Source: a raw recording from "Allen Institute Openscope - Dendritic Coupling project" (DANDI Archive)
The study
Awake head-fixed mice, free to run on a wheel, watch habituated Gabor sequences or natural movies, whose patterns are violated in later sessions. The project asks whether coupling between apical dendrites and somata depends on how well visual input matches predictions.

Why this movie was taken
It is one of many recordings, not chosen for what it shows, and may be uneventful. Female mouse 655042 (Cux2-CreERT2;Camk2a-tTA;Ai93, 98 days), lateromedial visual area; GCaMP6f in layer 2/3 pyramidal neurons brightens as calcium rises with activity. Two planes were recorded simultaneously: left, nominal 52 um, aimed at apical dendrites (may include upper somata); right, nominal 152 um, aimed at cell bodies. A bright cell can ghost at the same spot in the other panel. Forward movies: 'Touch of Evil' 0.7-9.7 and 10.7-19.7 s, 'worms' 20.7-29.7 s, 'flower' 30.7-39.7 s, 'Touch of Evil' 40.7-49.8 s; blank screen between. The mouse runs throughout (2.5 s means 23-74 cm/s, highest about 22.5-27.5 s). 160 frames over 50.12 s, about 0.31 s each (3 raw frames averaged), so brief events are blurred. Motion-corrected and denoised by the authors; fixed contrast per panel, gamma 0.7, downsized. Scale not recorded; orientation may be rotated or mirrored.

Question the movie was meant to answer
Does fluorescence change in either plane, where and when, and is any change related to the movies, blanks or running, or shared between planes?

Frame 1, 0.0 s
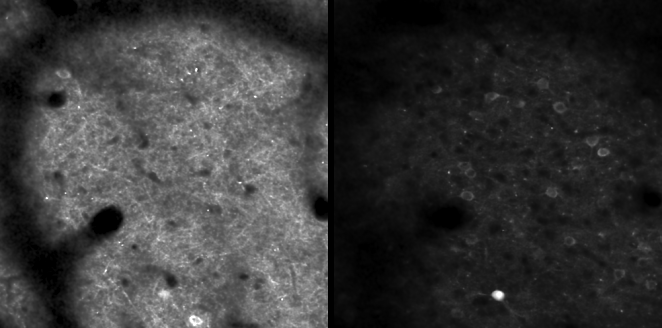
Layer 2/3 pyramidal neurons of the lateromedial visual area are being sampled at two depths. Their apical dendrites rise toward the surface, where they are known to receive long-range and feedback input, while their somata integrate this with feedforward drive and fire. Spikes and dendritic depolarisation let calcium in, and GCaMP6f reports it. The experiment probes whether dendrites and somata respond together as movies alternate with blank screen in a running mouse.

In the shallow plane, fine dendrites and probably axons of labelled cells form a dense neuropil mesh, with bright puncta that may be processes crossing the plane, boutons or spines. A few upper somata also lie here. Large surface vessels border the tissue and penetrating vessels pierce it, dark because blood carries no indicator.

In the deeper plane, somata are scattered, mostly dim rings because GCaMP is largely excluded from the nucleus. One cell is intensely bright and filled, so it may be very active, or overloaded with indicator that has entered the nucleus. A faint patch at its matching position in the shallow plane is probably its ghost.

The first movie has not yet started and the mouse is already running. Most somata look near resting brightness, but one frame cannot separate activity from expression level.

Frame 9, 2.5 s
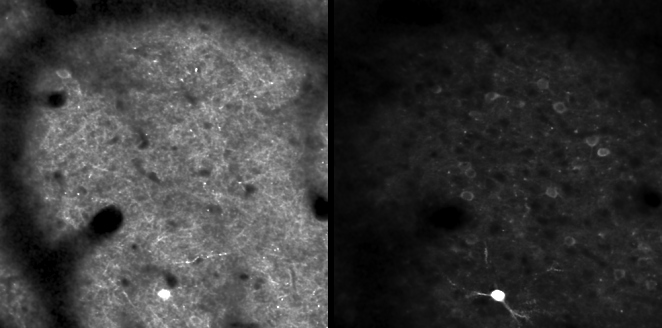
One deep neuron has fired a strong burst, about 1.8 s into the first movie. Its soma brightens sharply at 2.5 s along with dendrites radiating from it, and separate segments nearby light up with it, probably the same cell's branches passing through the plane. Calcium entry along the arbor is what backpropagating spikes would produce, though dendritic input could contribute. This neuron is clearly still responsive, even if its high baseline reflects heavy indicator. Its matching patch in the shallow plane jumps in step, which strengthens the ghost reading.

A thin beaded shallow process near that position starts rising at about 1.6 s and is already near its peak at 2.2 s, before the burst. It matches no deep structure, so it is not a ghost, and could be this cell's apical branch or another neuron's process.

Separately, a shallow soma bright at 0.0 s fades within about 0.6 s, a decaying transient that began before the movie. A straight process near the ghost flashes at 0.3–0.6 s.

Just after movie onset, a deep soma beside the small cluster of dim somata rises at 0.9 s, peaks at 1.3 s and is nearly back by 1.9 s; another near the far tissue edge brightens faintly with it, so a few cells may respond to onset. The neuropil rises by only 1–2%, so neither movie nor running broadly recruits the population here.

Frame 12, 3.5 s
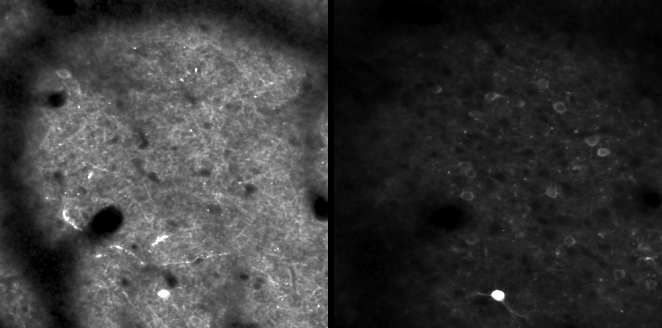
Several separate dendritic segments in the shallow plane, grouped around the penetrating vessel, take in calcium together. They are at rest at 2.8 s, bright at 3.2 s and brighter at 3.5 s. Their shared onset suggests branches of one apical tuft crossing the plane, driven by a regenerative dendritic event or backpropagating spikes, although co-activated branches of different neurons would look similar. The beaded stretch could instead be axonal. Nothing brightens at the matching positions in the deep plane, so these are not ghosts.

The strongly bursting deep neuron is meanwhile recovering: calcium falls in its dendrites, clearest from 3.2 s. The new shallow event therefore probably belongs to another cell. No other deep soma clearly rises with it, but its soma may lie outside the sampled plane, so this does not show dendrite–soma decoupling. A few fine deep processes far from the bursting cell also brighten by 3.5 s.

The event starts about 2.5 s into the movie with the surrounding neuropil largely unchanged, so it is sparse and not locked to movie onset.

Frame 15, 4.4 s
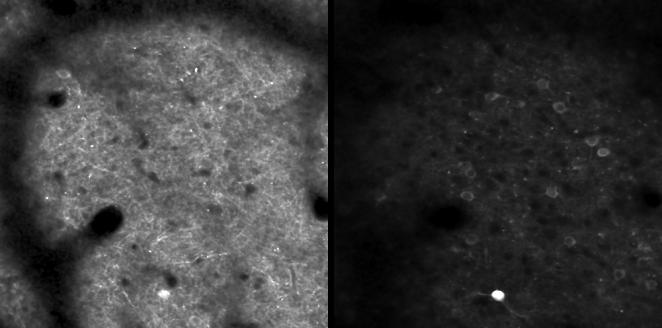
The shallow dendrites are clearing their calcium, and the putative tuft event ends as a single brief transient. The segments around the penetrating vessel dim together by 3.8 s and are nearly at neuropil level by 4.1–4.4 s. Pumps and exchangers probably remove the calcium, with GCaMP6f unbinding slowing the visible decay. Falling together after a shared onset strengthens the idea of branches of one cell, though co-active neighbours remain possible.

The thin beaded process keeps more of its signal and is still visible at 4.4 s. It may therefore be an axon or another neuron's dendrite, or may simply have a higher resting brightness.

In the deep plane, the bursting neuron's dendrites keep fading and its soma follows: the less saturated ghost roughly halves between 3.2 and 4.4 s. The distant fine processes have also faded.

Beyond the large vessel, a compact, soma-sized deep structure emerges at 4.4 s, about 3.7 s into the movie. A shallow punctum lies near its matching position but is much smaller, so a newly active neuron is likelier than a ghost. A couple of other shallow puncta brighten at 4.1 s. With the movie and running continuing, neither sustains the earlier activity.

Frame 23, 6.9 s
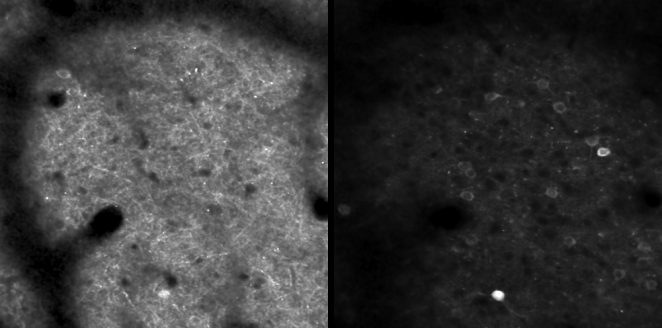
A second deep neuron fires, late and abruptly. Its soma, one of the close pair beyond the middle of the field, is near baseline at 6.6 s and bright by 6.9 s. The signal forms a ring around a darker nucleus, as expected of a healthy cell with cytosolic GCaMP, so a spike burst is likely. A faint patch at its matching shallow position is probably its ghost. Another deep soma at the tissue edge emerges faintly at 6.6 s and strengthens by 6.9 s. Nothing clearly matches it in the shallow plane, so it is not a ghost. Both rise about 6 s into the movie, possibly to particular images, though one presentation cannot show this.

Before them, the soma-sized deep structure beyond the large vessel is strongly active from 4.7 to 5.4 s and fades by 6.3 s. A compact deep structure under the cluster of dim somata also flashes weakly at 5.4 s.

Shallow puncta beside the small vessel flash at 6.6 s and are already fading at 6.9 s, while the neighbouring soma barely changes, suggesting local dendritic or axonal activity.

The earlier bursting neuron keeps clearing calcium: its dendrites, soma and ghost dim by 6.9 s. The beaded process also fades, so its brightness was mainly a slow transient, not a high resting level.

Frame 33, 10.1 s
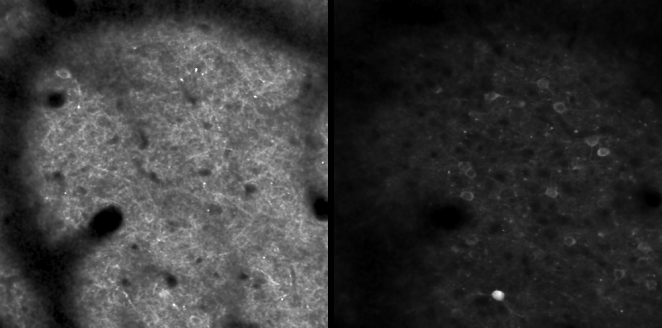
The second deep neuron stops firing strongly and clears its calcium. Its soma is still slightly brighter at 7.3 s, falls most steeply from then to 7.9 s, and levels off by about 8.5–9.1 s with no clear second rise, as expected after one short burst. It remains brighter than its neighbour, which could mean higher indicator expression or low ongoing firing. The soma at the tissue edge is already lost by 7.6 s, so its event was smaller or briefer, though slight movement through the focal plane could also make a cell appear and vanish.

The first bursting neuron recovers far more slowly. Its soma and ghost are still dimming at 10.1 s, perhaps because abundant indicator buffers calcium and prolongs its removal, or because it kept firing a little: its decline pauses between about 4.5 and 5.7 s.

A few deep puncta flash at 7.6 s without a clear somatic partner, probably small dendritic or axonal events. The blank begins at 9.7 s, and by 10.1 s the neuropil of both planes has dipped by only 1–2%, with no new somatic response. Running continues as these transients decay, so it does not by itself sustain them.

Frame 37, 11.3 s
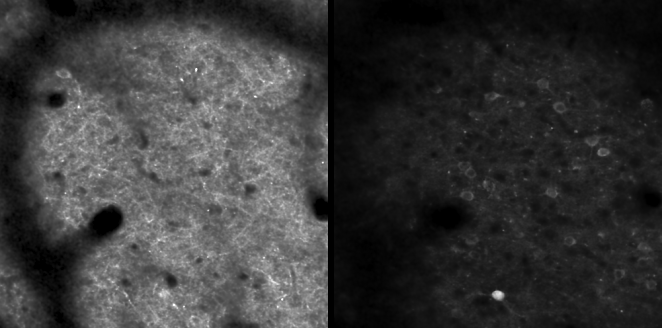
Two deep neurons take in calcium just after the second showing of the first clip starts, probably because each fires a few spikes. One, near the edge of the tissue on the far side of the bright pair, appears at 11.0 s and is a clear ring by 11.3 s. The other, beside the small cluster of dim somata, begins at 11.0 s and stands out at 11.3 s. Neither has an obvious counterpart in the shallow plane.

Their peak, about 0.6 s after movie onset, repeats the first showing, when the cluster-side cell peaked at 1.3 s and the edge cell brightened faintly. A visual response to the clip's start is therefore likelier than chance firing, although two showings cannot settle it. Most other somata again stay at baseline.

The neuropil of both planes also rises by about 2–3% within a second of onset, recovering from a small dip in the blank. The blood-filled vessels do not brighten with it, so stray screen light is an unlikely cause; weak, widespread input is more plausible, though small focus or blood-volume changes could contribute. A few shallow puncta beyond the penetrating vessel brighten from 10.7–11.0 s, probably boutons or small dendritic segments. The two earlier bursting neurons show no new burst.

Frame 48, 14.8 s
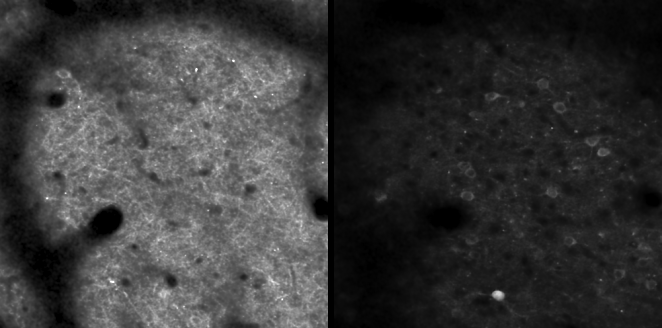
The putative apical tuft around the penetrating vessel fires again at almost the same point in the repeated clip. Its segments are quiet at 12.6 s, take in calcium by 13.2 s, brighten at 13.6 s and are nearly cleared by 14.2 s. That is about 2.5–2.9 s into the movie, matching 3.2–3.5 s in the first showing, so particular images probably drive this event, although two showings cannot exclude coincidence. Recruitment is only partial: the thick segment farthest along from the vessel, bright at 3.5 s, stays dark, and another responds weakly. Either a tuft can be engaged branch by branch, or the segments belong to more than one neuron. The fine deep processes far from the bursting cell also repeat at 13.2–13.6 s, but no deep soma clearly joins, so the parent cell remains unidentified.

The bursting neuron does not repeat its burst around 12.5 s, so its firing was less reliable. The two neurons that rose after movie onset fade, the cluster cell by about 12.0 s and the edge cell more gradually.

Beyond the vessel, the soma-sized deep structure emerges again by 14.2 s, peaks at about 14.5 s and is still bright at 14.8 s. Its earlier event began at 4.4 s, so it too fires about 3.5–4 s into the clip. A thin shallow dendrite beside the small vessel brightens at 13.9–14.5 s.

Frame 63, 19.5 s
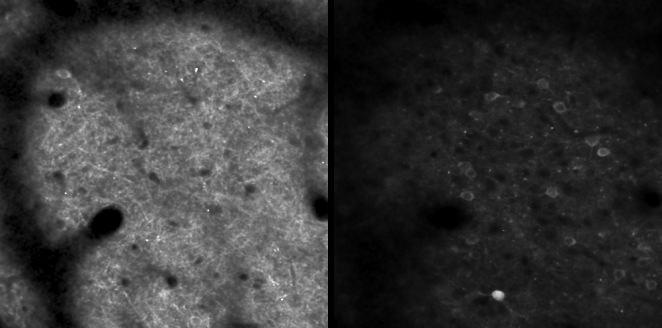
The second deep neuron, one of the close pair, fires again at the same point in the repeated clip. Its soma is near its earlier level at 16.4 s, a bright ring at 17.0 s and fading by 18.0–18.9 s. That is about 6.3 s into the movie, against 6.2 s in the first showing. A soma at the tissue edge, apparently the one that accompanied it before, also reappears faintly at 16.4 s, is clearer at 17.0 s and is lost by 18.0 s. The shallow puncta beside the small vessel, which flashed at 6.6 s, repeat too, more weakly, at 16.4–16.7 s. Several elements repeating together strengthens image-driven firing and makes chance focal movement a weaker explanation for the edge cell. The partner in the pair stays flat, so selectivity differs between immediate neighbours.

The soma beyond the vessel fades by 15.8 s, ending as a brief transient. A small shallow spot near the first bursting neuron's ghost brightens slowly, peaking at about 15.1 s while that neuron is silent, probably a local dendritic or axonal event.

Another compact group of shallow puncta flashes at 16.1–16.4 s and is gone by 17.0 s; it did not appear at this point in the first showing. None of these matches the active somata, so dendrite–soma coupling remains untested for these cells. The first bursting neuron shows no new burst.

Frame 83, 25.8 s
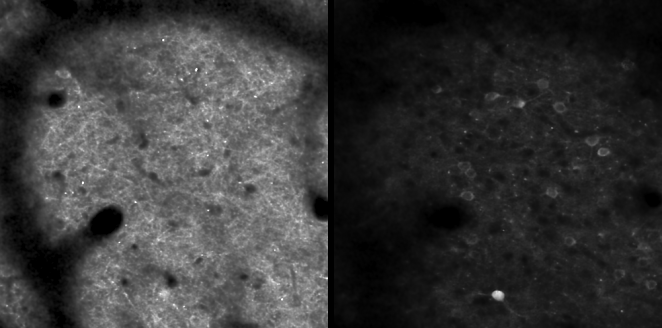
Two short dendritic stretches, one in each plane, take in calcium about a second into the new "worms" clip. The deep one, beside the dim upper somata, is already bright at 21.4 s, peaks at 21.8 s and retains about a fifth of its signal at 22.7 s. The shallow, linear one beyond the large vessel appears only at 21.8 s and is gone by 22.4 s. Their positions do not match, so neither is a ghost, and the different onset and duration favour separate neurons. Neither has an identifiable active soma.

The neuropil of both planes rises by 2–3% at the same moment, as it did after the previous clip onset, so "worms" onset probably brings weak, widespread input as well.

At about 5 s into the clip, a different deep neuron fires abruptly: its soma is undetectable at 24.9 s and bright at 25.8 s, along with a process leaving it, suggesting a spike burst reaching its dendrites. A fainter soma also emerges near the tissue edge.

The first bursting neuron and its ghost look modestly brighter, probably renewed firing.

Shallow puncta flash separately at 22.7 and 24.9 s. The neuropil does not rise further during the fastest running, so no broad locomotion-driven increase is visible.

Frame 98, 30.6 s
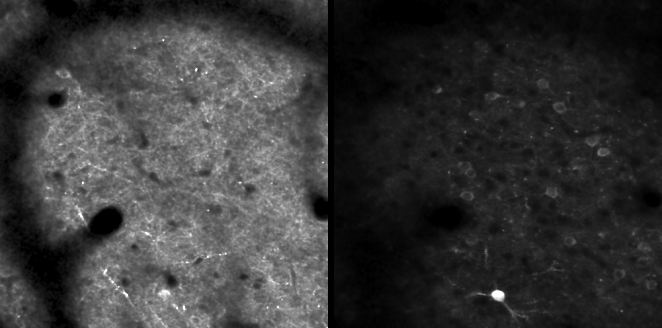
The deep neuron that began firing about 5 s into "worms" reaches a full burst, and shallow dendrites follow it. Its soma is faintly bright at 25.8 s and strong by 26.2 s, with calcium filling several radiating dendrites by 26.5 s. Only then do at least seven short shallow segments scattered around its matching position light up; they peak at 26.8 s and are mostly gone by 27.1–27.4 s. They have no deep match and were quiet before, so they are probably its apical tuft, joining about 0.3–0.6 s after the soma. That order favours backpropagating spikes over tuft input as the start. The round shallow spot directly over the soma is probably its ghost. Its deep dendrites have largely cleared by 27.4 s, while the soma falls to half only at about 27.7 s, as expected because thin processes, with more surface per volume, shed calcium faster. A separate deep process elsewhere flashes at 27.1–27.4 s.

Several widely scattered shallow puncta brighten in step over seconds, peaking near 29.3 s, probably varicosities of one axon.

The first bursting neuron then fires strongly, its dendrites bright at 30.6 s. A knobbly shallow dendrite and clumps beside its ghost, and branches beside the large vessel, light up mostly without matching deep structures. They may be its apical tuft, yet none lit during its 2.5 s burst. The beaded process had climbed slowly beforehand and barely jumps, so it is probably another neuron's.

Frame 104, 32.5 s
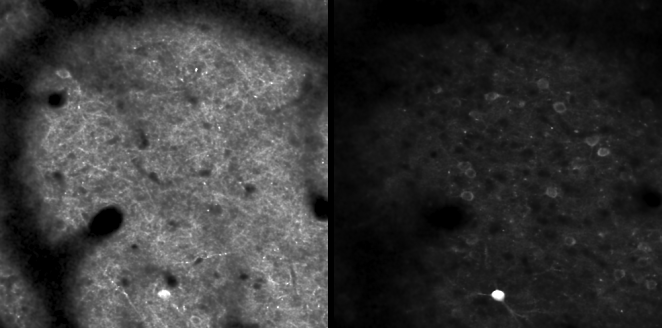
The first bursting neuron, the knobbly shallow dendrite and the clumps beside its ghost peak together at 30.9 s. Soma and radiating deep dendrites brighten with them, which suits one cell whose spikes and tuft calcium are coupled. The shallow branches beside the large vessel behave differently: they were already at full strength at 30.6 s, when the deep dendrites had reached only about half, so they either led or belong to another neuron. At about 0.3 s per frame this order is only suggestive. The 30.6 s frame also touches the start of "flower" at 30.7 s, so a trigger by clip onset is neither shown nor excluded.

The shallow branches then shed most of their calcium by 31.5 s and the deep dendrites more gradually, while the soma and its ghost stay bright.

A separate forked shallow dendrite near the smaller penetrating vessel, with a short neighbouring segment, flashes at 31.8 s and fades by 32.2 s. A deep punctum close beneath it, slightly offset, is visible from 31.5 s and could be its apical trunk in cross-section. A deep soma at the margin of the field, far from both, also brightens from 31.5 to about 32.2 s. Most other deep somata stay level, and the neuropil shows no onset rise, so "flower" evokes no population response here.

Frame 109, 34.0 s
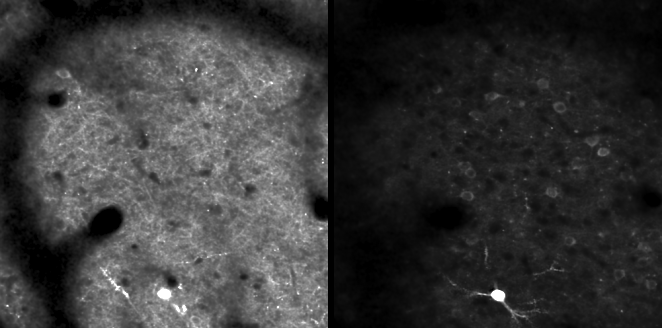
The first bursting neuron fires a third strong burst, about 3 s into "flower", and nearby shallow dendrites join in. Calcium declines to 33.4 s, then by 33.7 s floods the soma, its radiating deep dendrites and separate deep segments, probably branches of the same arbor. In the same frame the knobbly shallow dendrite lights up beside the ghost, probably with spines giving it that outline. It matches no deep structure, so it is not simply a ghost. The shallow clumps nearest the soma's ghost lie over deep dendrites, but stayed dark at 2.5 s when those dendrites were bright, so they are probably real shallow branches and not bleed-through.

This second joint event strengthens the case for soma–tuft coupling for the knobbly dendrite and clumps, by backpropagating spikes, a dendritic calcium spike or both. The branches beside the large vessel, bright at 30.6–30.9 s, do not join, so they probably belong elsewhere or are recruited only sometimes. No shallow branch clearly rises early, and order within one frame is unresolved.

All these compartments remain bright at 34.0 s. The other deep somata and neuropil stay level, so neither movie nor running recruits them. Only a repeat of "flower" could show whether its images drove this burst.

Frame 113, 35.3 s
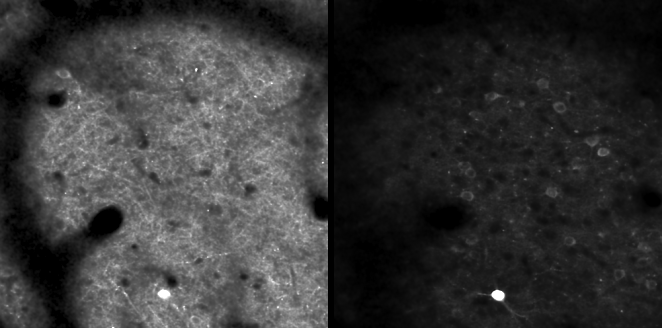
The first bursting neuron's third burst ends, and calcium clears fastest from its thinnest branches. The knobbly shallow dendrite and the clumps beside the ghost lose most of their signal by 34.4 s, leaving only a thin, faint line by 34.7–35.3 s. The separate deep segments dim just as quickly, while the thicker dendrites near the soma remain visible at 35.3 s. High surface-to-volume ratio probably lets membrane pumps empty fine processes sooner. The soma and its ghost remain too bright to time their recovery.

Distal deep branches and shallow ones falling together after a shared onset fits one arbor recovering from one brief event, with no prolonged tuft plateau visible. It still does not prove that they are connected.

The beaded shallow process fades more slowly and persists at 35.3 s, so it may be an axon or belong to another cell. Other somata and the neuropil stay level as "flower" and running continue, so neither sustains the burst.

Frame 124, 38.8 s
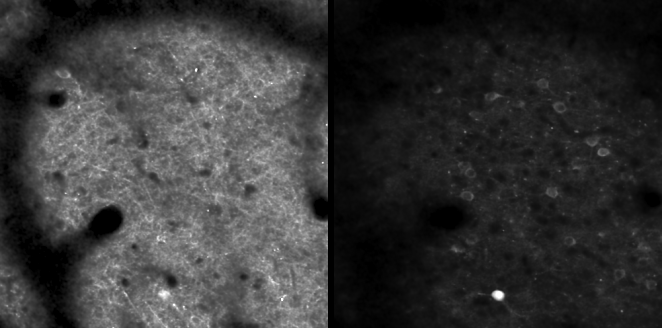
A straight shallow dendrite beside the first bursting neuron's ghost takes in calcium while that neuron's soma recovers. The dendrite is faint at 36.6 s, brightens by 37.2 s, peaks at 37.5 s and is mostly cleared by 37.8–38.1 s. Meanwhile the deep dendrites keep fading and the ghost, less saturated than the soma, dims, so no new somatic burst accompanies this event.

The dendrite runs alongside the thin line left after the last burst, not in continuation of it. It is the process that flashed at 0.3–0.6 s, and it stayed almost dark during the bursts at 2.5, 30.9 and 33.7 s. It is therefore probably another neuron's, and a purely local event in this cell's tuft is less likely.

A compact deep structure of about soma size, under the cluster of dim somata, becomes active at 37.2 s and stronger at 38.5 s. Nothing comparable appears above it, and the bursting neuron does not join, so this is probably a different neuron firing in short bouts.

Elsewhere in the shallow plane, two separated spots flash together at 35.9 s, and a short dendrite near the tissue edge flashes at 37.2 s. Neither has a clear deep partner. Most somata and the neuropil stay level as "flower" and running continue.

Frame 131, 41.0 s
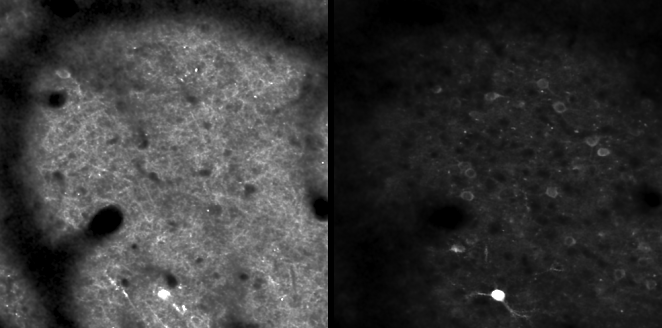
The first bursting neuron fires a fourth strong burst, with the same nearby shallow dendrites active alongside it. Its deep dendrites begin a modest rise by 40.3–40.7 s, during the blank. At 41.0 s calcium surges through the radiating dendrites, the separate segments, the knobbly shallow dendrite and the clumps beside the ghost. The small rise precedes the third showing of the first clip, so image onset did not start this activity, though it may have boosted it. No burst followed that clip's earlier onsets, which favours spontaneous firing or a variable response.

The knobbly dendrite has now joined three bursts, which favours a spiny tuft branch of this cell, without proving a connection. The beaded process across the small vessel stays dark, which supports an axon or another neuron.

The compact deep structure under the cluster of dim somata also rises from 40.3 s to a strong peak at 41.0 s. It has been active without the bursting neuron before, so it is probably a second neuron sharing some input.

Separately, a shallow dendrite near the far tissue edge brightens from 38.8 s, peaks at 39.4–39.7 s and has largely faded by 40.0–40.3 s without a clear deep partner. Other somata and the neuropil stay level.

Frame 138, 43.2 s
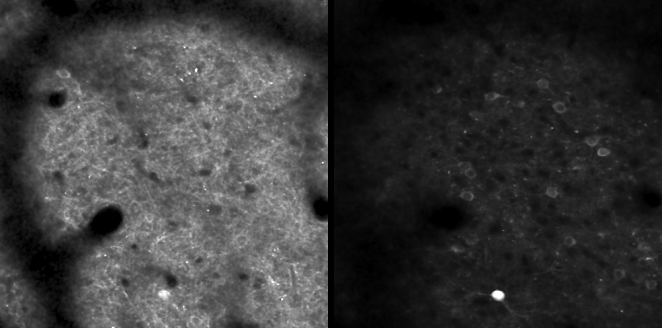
The first bursting neuron stops firing strongly and clears its fourth calcium load, the nearby shallow dendrites recovering with it. Soma, deep dendrites, the knobbly shallow dendrite and the clumps all stay bright at 41.3 s, then the shallow processes and the separate deep segments drop sharply by 41.6 s. The radiating deep dendrites lose most of their signal too but stay faintly visible, while the ghost dims slowly. This repeats the earlier sequence, probably through fast extrusion from thin branches and slow release from a heavily buffered soma.

Beyond the clumped part of the knobbly dendrite, a thin straight stretch lingers to about 42.9 s. It may be a separate neurite, or may simply have more indicator.

The two neurons that answered the clip's start before do so a third time: the cluster-side cell and the far-edge cell both peak at 41.3 s, about 0.6 s in, the former much more weakly than at 11.3 s. The neuropil rises by only 1–2%. A response to this clip's onset is now the likeliest reading for these cells.

No new burst comes near 42.5 s, the point in the clip when the first bursting neuron fired in the first showing, so two of three showings lacked it. This weakens image-locked firing. The compact deep structure fires weakly again at 42.6–42.9 s. A few shallow puncta appear at 43.2 s, too small and late to identify as the repeating tuft event.

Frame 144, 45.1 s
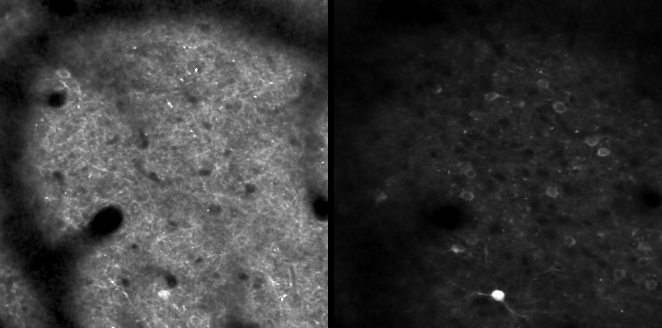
The putative apical tuft around the large penetrating vessel responds to the clip for a third time. Several separate segments surge together at 43.5 s, dim by 43.8 s and are nearly cleared by 44.1 s. This is about 2.8 s into the clip, as in both earlier showings, so image-driven input is now much likelier than coincidence. The thick segment that stayed dark in the second showing joins again, so recruitment within the group varies. The small shallow spots at 43.2 s, which I thought too small and late, sit on these segments and were probably its onset. The two fine deep processes that accompanied both earlier events fire again from 43.2 s, but one lies far across the field and no deep soma clearly joins, so the parent cell remains unknown.

Beyond that vessel, the soma-sized deep structure emerges at 44.4 s, peaks at 44.8 s and persists at 45.1 s. It rose about 3.5–4 s into both earlier showings as well, so it repeats in all three. A thin shallow dendrite beside the small vessel also recurs, at 44.4–45.1 s, more strongly than at 14.2 s.

At 45.1 s the first bursting neuron begins another calcium rise: its radiating dendrites and a separate deep segment brighten, while the knobbly shallow dendrite has barely started. The compact deep structure under the dim cluster is already strongly active. Neuropil and most other somata stay level.

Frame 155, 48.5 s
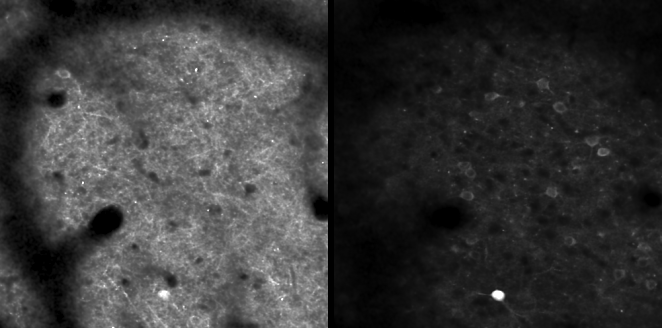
The close pair's responsive neuron fires for a third time at nearly the same point in the clip. Its soma is near baseline at 46.7 s, a bright ring at 47.3 s and fading by 47.9 s, about 6.6 s in, against 6.2–6.3 s before. A faint tissue-edge soma, apparently its earlier companion, precedes it again at 46.7 s and is gone by 47.9 s. The shallow puncta beside the small vessel also flash for a third time, at 46.3–46.7 s. Image-driven firing is now the likeliest explanation, especially since the other member of the pair stays flat again. The soma beyond the large vessel also repeats, ending by 46.3 s.

The first bursting neuron completes a fifth burst, peaking at 45.4–45.7 s and flooding its deep dendrites, the knobbly shallow dendrite and the clumps beside its ghost. The deep dendrites were already rising at 45.1 s when the knobbly dendrite had barely begun, so no tuft lead is visible this time. Shallow signal falls mostly away by 46.0–46.3 s, and the deep dendrites with it, while the soma and ghost stay bright for seconds. Neither earlier showing had a burst here, so its firing remains poorly locked to images, yet consistently shared since 30 s with those shallow branches. The compact deep structure under the dim cluster peaks at the same time, as at 41.0 s.

